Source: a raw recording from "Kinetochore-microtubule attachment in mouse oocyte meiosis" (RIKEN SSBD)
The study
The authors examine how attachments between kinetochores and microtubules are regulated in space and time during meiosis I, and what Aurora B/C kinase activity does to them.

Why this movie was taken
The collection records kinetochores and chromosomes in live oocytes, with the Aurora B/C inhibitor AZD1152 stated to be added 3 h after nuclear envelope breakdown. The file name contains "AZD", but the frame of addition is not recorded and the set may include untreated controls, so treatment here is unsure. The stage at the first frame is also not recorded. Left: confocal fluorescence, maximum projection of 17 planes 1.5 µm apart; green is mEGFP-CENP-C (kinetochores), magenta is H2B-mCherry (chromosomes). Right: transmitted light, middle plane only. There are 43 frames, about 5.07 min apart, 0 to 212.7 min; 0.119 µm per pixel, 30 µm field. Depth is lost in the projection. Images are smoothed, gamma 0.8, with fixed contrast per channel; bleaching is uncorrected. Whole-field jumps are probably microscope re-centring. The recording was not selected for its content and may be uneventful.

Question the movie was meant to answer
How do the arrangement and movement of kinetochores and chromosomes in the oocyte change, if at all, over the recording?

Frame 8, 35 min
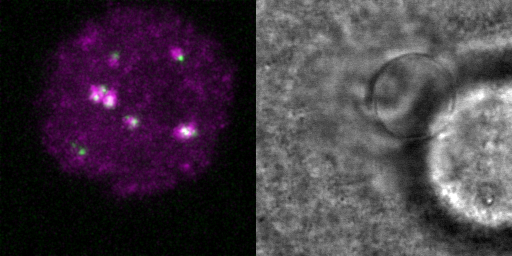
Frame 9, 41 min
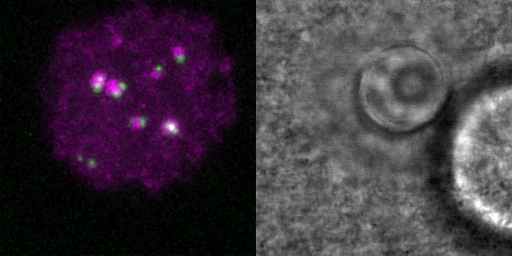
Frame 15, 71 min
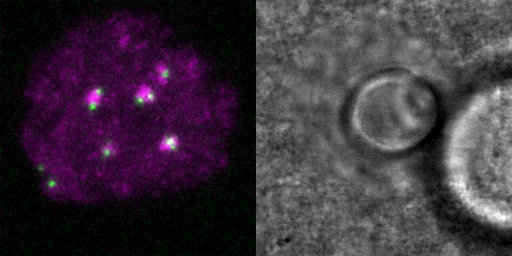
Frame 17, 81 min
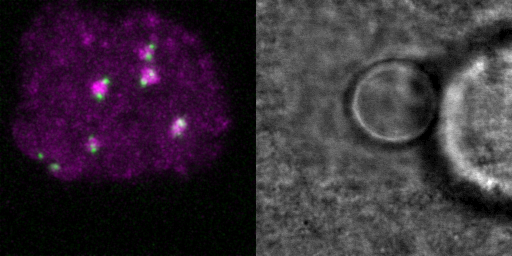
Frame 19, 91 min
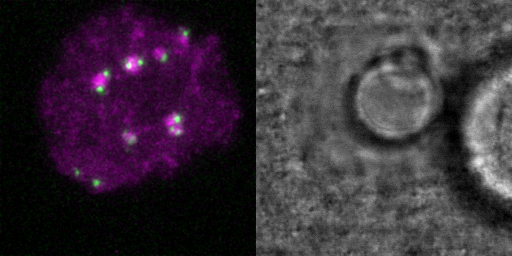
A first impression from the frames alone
A small round body travels with one centromere-bearing chromatin mass, suggesting a second nucleolus. The notes left this ring-like body unidentified. When the two panels are lined up by eye, it lies beside a bright H2B/CENP-C mass in most frames where it is visible, usually within about 1-3 µm and inside the chromatin outline. This holds after it emerges at the nucleolar edge (91-122 min), through the 132-142 min shifts, and again as a rounded or dark body near the right-hand mass at 172-187 min. A cytoplasmic vesicle would not be expected to keep one chromatin partner through so much rocking. Mouse prophase oocytes can contain more than one nucleolus, with pericentromeric chromatin at the surface. A second, smaller nucleolus would explain why that mass and its neighbours swing separately from those on the main nucleolus. The match is by eye, between a single transmitted plane and a projection, and I may have linked different bodies across gaps.

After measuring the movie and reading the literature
Possible small second nucleolus beside centromere clusters
In one mouse egg cell, a round body about 4-5 µm wide moves around the large nucleolus for nearly two hours and later lies between two centromere-bearing chromatin clumps, as a small second nucleolus might, but nothing in the movie labels it and it is not shown to be tied to one clump.

The nucleus of this oocyte is still intact and holds one large nucleolus with centromere clumps at its rim. The first reader saw a smaller round body and proposed that it travels with one clump, as a second nucleolus would.

The tests that would establish this are mostly missing or negative. No nucleolar marker, lamin boundary or depth is available. A small nucleolus should exclude chromatin: the main nucleolus shows an H2B deficit (0.79), but the body does not (1.07 against 1.05 at random sites, 11 frames). And the named clump, A, does not predict the body's position better than a clump on the main nucleolus: 1.42 against 0.99 µm early, 1.61 against 1.59 late.

What survives is narrower. The body is visible in 23 of 23 frames from 30 to 142 min: first through the main nucleolus, then crossing its rim, then beside it. Its steps are at most 3.0 µm. It lies within 3 µm of A in 12 of 23 frames and within 4 µm in 16, not "1-3 µm in most". Correct pairing in time beats every shifted pairing for A, but with so few frames this gives only p=0.043 over all frames, and one other clump passes too, so shared rocking contributes.

The best evidence was not in the original note. In 11 measured late frames the body lies between A and a smaller CENP-C clump, 1.4 µm from their midpoint, against 2.8-2.9 µm for mismatched times. Allowing any blob as second clump weakens but keeps the effect (1.09 against 1.77 µm).

Could projection produce this? In part. It flattens depth, so closeness and "between" may be apparent only, and it can fill a real hole in H2B, making that test weak. A body above or below the nucleus could also fall inside its outline. Projection would not by itself create the ring, which is in a single transmitted plane, nor the agreement in time. Centres were placed by eye.

The claimed last frames are unsafe: 36 shows a ring, but 30-34 are untraceable and 37-38 merge with a large inclusion's halo. In three other oocytes there is no clear repeat: one ambiguous, one without, one untestable.

A small second nucleolus remains the best reading (about 60%), with a vesicle on the nucleus or another nuclear droplet as live rivals. Multiple nucleoli and their coalescence are known (PMC9424315), as is centromeric chromatin at the nucleolar rim (PMC10380668). The source abstract does not treat nucleoli. Probably an ordinary phenomenon, in one cell.

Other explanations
1. Cytoplasmic vesicle or small oil droplet above or below the nucleus, perhaps lodged in a fold, about 18%. For: negative hole test; a large round inclusion, probably an injection droplet, lies beside the nucleus here and in the other oocytes (my reading); rigid nuclear motion predicts the early positions as well as A does. Against: it stays between A and C late, when a rigid fit does worse (8 of 12 frames).
2. Another nuclear droplet, such as a speckle or interchromatin granule cluster, about 15%. For: round 1-4 µm bodies described in preovulatory oocytes. Against: those number 10-20, whereas one body is conspicuous here; liquid droplets in PMC9424315 are said to lack apparent chromatin association, though nucleoli are also counted among droplets there.
3. Vacuole of the main nucleolus or ball-lens effect, about 4% here. Against: the body leaves the nucleolar outline. Still open for the L15 ring.
4. Different bodies joined across gaps, about 3% for frames 7-29 (steps ≤3.0 µm); a real possibility for frames 35-38.

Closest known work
Nearest opened: PMC9424315 (passages). In growing mouse oocytes nucleoli fall in number and grow in size, linked to cytoplasmic forces and droplet coalescence; fully grown Fmn2 mutants have one large or two smaller nucleoli, shown in bright field. Same: more than one round nucleolus in an oocyte nucleus. What is left as new: only that, in one cell, a small body was followed for about 110 min near CENP-C clumps; not found in the passages read.
PMC4016838 (opened, passages): time-lapse at meiotic resumption; heterochromatin clumps stay around the nucleolus until GVBD. Differs: no second body in the passages read.
PMC10380668 (opened, passages): review; chromocentres and centromeric DNA move to the nucleolar periphery; mentions "atypical nucleolus/nucleoli".
PMC4921027 (opened, passages): nucleolus-like body composition; 10-20 round granule bodies of 1-4 µm (rival 2).
PMC10716162 (not opened, abstract): chromocentres dynamically associate with the oocyte nucleolus.
PMC6101414 (not opened, abstract): small nucleolus precursor bodies fuse into one in zygotes.

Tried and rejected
Exclusive partnership with A: rejected as unproven (worse than M1 early, tied late). H2B hole: negative unmasked (confounded by masses) and masked. Clump B as partner: not coupled. Simple permutation p values: kept only beside circular-shift values, which reach just 0.043-0.09. Automatic ring centring drifted in frames 20, 21, 24 and 29 and was replaced by seeds checked in high-pass views. C in frame 18 was reassigned after inspection; dropping that frame changes little. Body not found in frames 30-34; patch in 37-38 rejected as inclusion halo.

